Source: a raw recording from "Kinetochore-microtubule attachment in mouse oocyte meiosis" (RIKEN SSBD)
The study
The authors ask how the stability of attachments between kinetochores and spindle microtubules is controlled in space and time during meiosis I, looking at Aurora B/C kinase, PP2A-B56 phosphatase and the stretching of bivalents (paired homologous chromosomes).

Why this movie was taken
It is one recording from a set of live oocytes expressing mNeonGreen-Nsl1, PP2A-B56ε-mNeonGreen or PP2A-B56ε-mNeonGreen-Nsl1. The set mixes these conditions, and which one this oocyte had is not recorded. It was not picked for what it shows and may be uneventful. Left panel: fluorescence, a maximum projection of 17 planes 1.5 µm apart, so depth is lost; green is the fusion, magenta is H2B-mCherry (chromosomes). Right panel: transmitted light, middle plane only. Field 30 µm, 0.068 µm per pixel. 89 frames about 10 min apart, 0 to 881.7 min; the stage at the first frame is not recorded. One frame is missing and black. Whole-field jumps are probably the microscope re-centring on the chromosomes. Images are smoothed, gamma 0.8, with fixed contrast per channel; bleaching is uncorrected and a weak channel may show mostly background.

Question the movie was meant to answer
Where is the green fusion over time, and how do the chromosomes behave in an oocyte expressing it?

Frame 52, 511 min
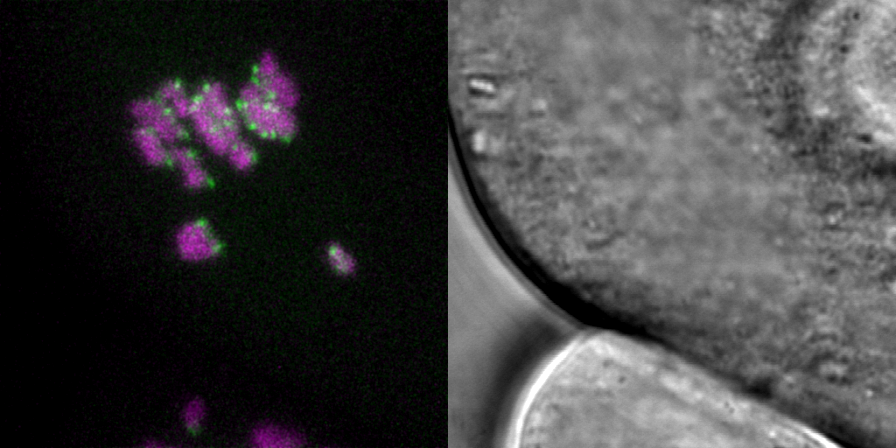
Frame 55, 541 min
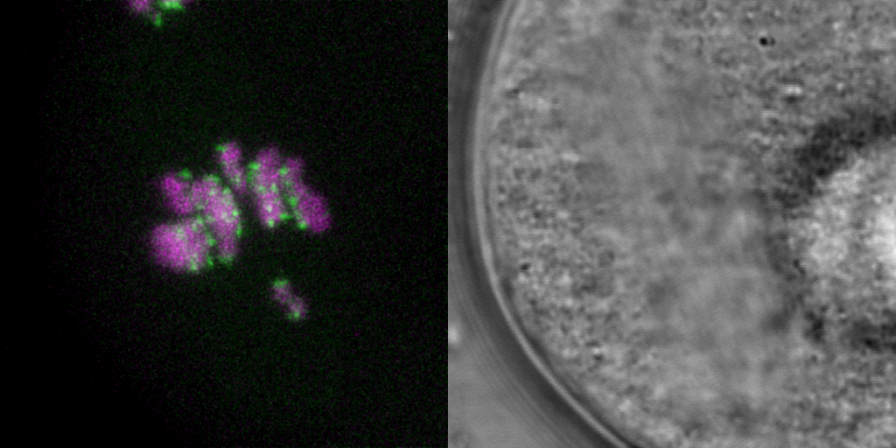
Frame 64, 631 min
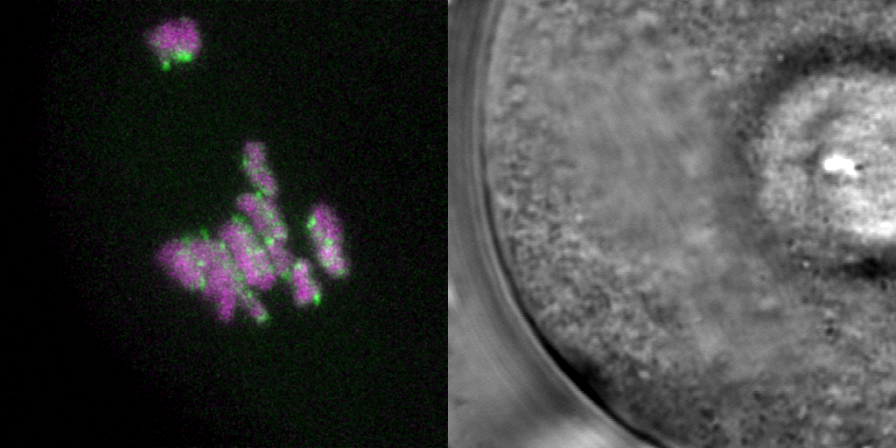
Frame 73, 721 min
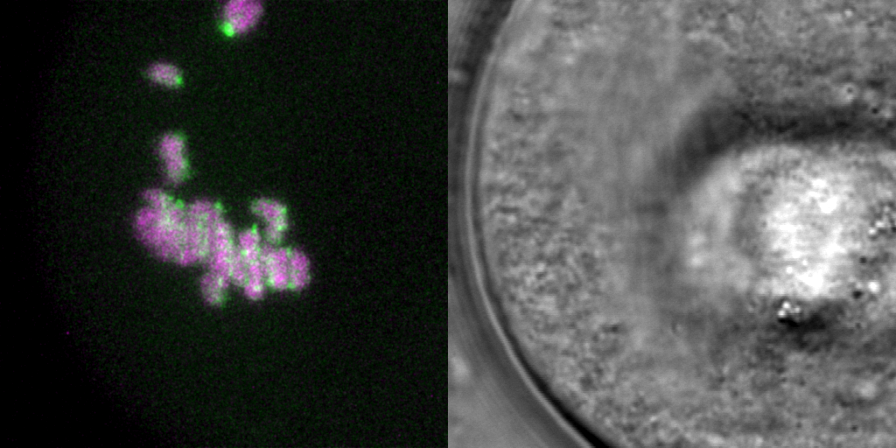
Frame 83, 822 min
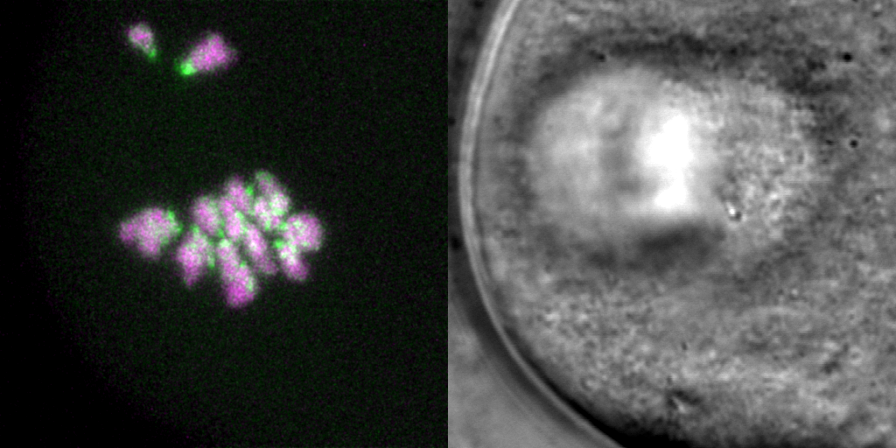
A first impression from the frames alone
The fusion coats whole chromosomes in meiosis II although arms stayed almost bare in meiosis I. Seen: from about 450 min the arm signal rises about sixfold over its 401 min level and plateaus near the end, while H2B-mCherry rises by about a third. Bivalent arms at comparable compaction in meiosis I lack this coat. Known: B56 can bind chromosomal RepoMan under CDK1 control. Inference: a chromatin receptor, or B56 access to it, appears after meiosis I, or kinetochore sites saturate and excess spills onto arms. The slow rise over hours suggests accumulation rather than a single cell-cycle switch.

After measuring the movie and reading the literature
Phosphatase fusion gradually coats whole egg chromosomes
In three of four mouse oocytes, a fluorescent fusion that probably carries the phosphatase subunit PP2A-B56 slowly coats whole chromosomes in the second meiotic division, after only a faint arm signal in the first, while a fourth oocyte, probably carrying only a kinetochore protein, stays almost bare.

What cannot be tested comes first: the construct in each oocyte is unrecorded, no receptor was removed, and no oocyte was held in metaphase I, so cause and mechanism are inferred.

The observation holds. In the main movie arm signal rises about ninefold between 401 and 882 min while H2B rises 1.7-fold; their ratio goes from 0.11 to 0.65 and flattens after about 810 min. The movies are maximum projections, and crowding on the plate does inflate these values. I therefore remeasured isolated chromosomes only. The coat survives: 0.03 early in meiosis I, 0.58 in late meiosis II. It also survives in L25 (0.07 to 0.35) and L10 (0.005 to 0.13, three measurements), but not in L2 (0.015 to 0.03). That is 3 of 4 oocytes. Glare from kinetochores does not explain it, since L2 has equally bright spots and dark arms.

L2 also holds much free fusion in its cytoplasm, so free fusion and occupied kinetochores are not enough to coat chromosomes. The coated three, and not L2, show a bright green body between separating chromosomes at anaphase, where B56 is known to join KIF4A. I infer that the coat follows the B56 part, with L2 carrying Nsl1 alone. Agreement is 4 of 4, but only one oocyte lacks the coat.

The first reader's idea that access appears only after meiosis I is too sharp: isolated chromosomes already gain some arm signal late in meiosis I in L10 and L25, though in the main movie only one late measurement exists. My own first reading, a clean loss at anaphase, also weakens. In isolated chromosomes the main movie barely drops (0.068 to 0.058) and then exceeds its late meiosis I value; L25 drops but rebounds in telophase; and the plate in L2 shows an apparent drop as well.

One comparison still suggests more than elapsed time. From 461 to 501 min the polar body's chromosomes are coated 3-5 times less than the egg's in all five frames, although they overlapped earlier. Cell-cycle state or a smaller supply of fusion would both explain this.

The most economical account is B56-dependent chromatin binding that grows as expressed protein accumulates, with cell-cycle control possible. RepoMan is a candidate: in human mitotic cells Cdk1 promotes its B56 binding (PMC4703885), the nearest paper I opened. What remains new is the coat in mouse meiosis II. Shugoshin 2 is an alternative.

The source abstract covers kinetochore recruitment in meiosis I; the full paper was not accessible. Searches found no report of this coat. The fusion is over-expressed, so relevance to native phosphatase is open.

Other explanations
1. Rising expression/accumulation alone onto a constant B56 receptor. For: hours-long rise, cytoplasm up about 3-4x, little true anaphase reset in the main movie. Against: polar-body chromosomes lag at the same clock time (a smaller or dimmer polar-body supply could explain this; its cytoplasm reads lower). About 45% alone.

2. Kinetochore saturation with overflow. For: kinetochores flat in MII while arms rise. Against: L2 has flat kinetochores and much free fusion but almost bare arms; L10 coats although its kinetochores are weakly labelled. Non-specific overflow about 10%; overflow to a B56 receptor remains open.

3. A receptor or access appearing only after meiosis I (first reader). Partly against: weak arm signal already grows in late meiosis I on isolated chromosomes in L10 (0.005 to 0.048) and L25 (0.067 to 0.099). A change in access is not excluded.

4. Receptor identity: RepoMan (Cdk1 promotes B56 binding, PMC4703885), shugoshin 2 (B56ε carries its signature, PMC6398977), KIF4A (binds B56, but not seen with it on mitotic axes, PMC7041678). None tested.

5. Halo, bleed-through, overlap, focus, bleaching: contribute to plate values, but below 5% as the cause of the MII coat.

6. Over-expression or sick oocytes: over-expression is certain; relevance to native B56 is open.

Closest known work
Nearest, opened (passages): PMC4703885. In human mitotic cells Cdk1 promotes PP2A-B56 binding to chromosomal RepoMan, B56 raises RepoMan's chromatin targeting, and the switch reverses at anaphase. Same: a chromosomal B56 receptor in M phase. Left as new: a B56-type coat over whole chromosomes in mouse meiosis II, building over hours, weaker in the polar body.

PMC7787666 (opened, passages): C. elegans oocytes, B56 on meiotic chromosomes and central spindle largely through BUB-1. Differs: worm, meiosis I, no hours-long coat.

PMC6398977 (opened, passages): HeLa, B56 isoforms at centromere or kinetochore; no arm coat in passages read.

PMC7072534 (opened, passages): review of PP2A-B56 in mouse meiosis I; no whole-chromosome coat in passages read.

PMC12436617 (opened, passages): endogenous PP2A and Sgo2 at mouse oocyte centromeres/kinetochores; no arm coat in passages read.

PMC7041678 (opened, passages): KIF4A-B56 at central spindle, not seen on mitotic axes.

PMC12871464, PMC5612927 (abstracts in search only): SGO2 on arms in hybrid mouse oocytes; Sgo2 centromere targeting.

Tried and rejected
- Clean reset of the coat at anaphase: my earlier reading from plate values, withdrawn as a firm claim after the isolated-chromosome test.
- 'Bare' meiosis I arms: weak rise is present, but the roughly 4x plate rise in the main movie is partly overlap; only 1 isolated late measurement there.
- Kinetochore blur and bleed-through as the cause: rejected.
- Absolute arm/cytoplasm ratio: abandoned, display clipped.
- Spindle-dependent coat: not supported, off-spindle chromosomes are coated, often somewhat less.
- Polar-body lag before 450 min: not seen, egg and polar body overlap.

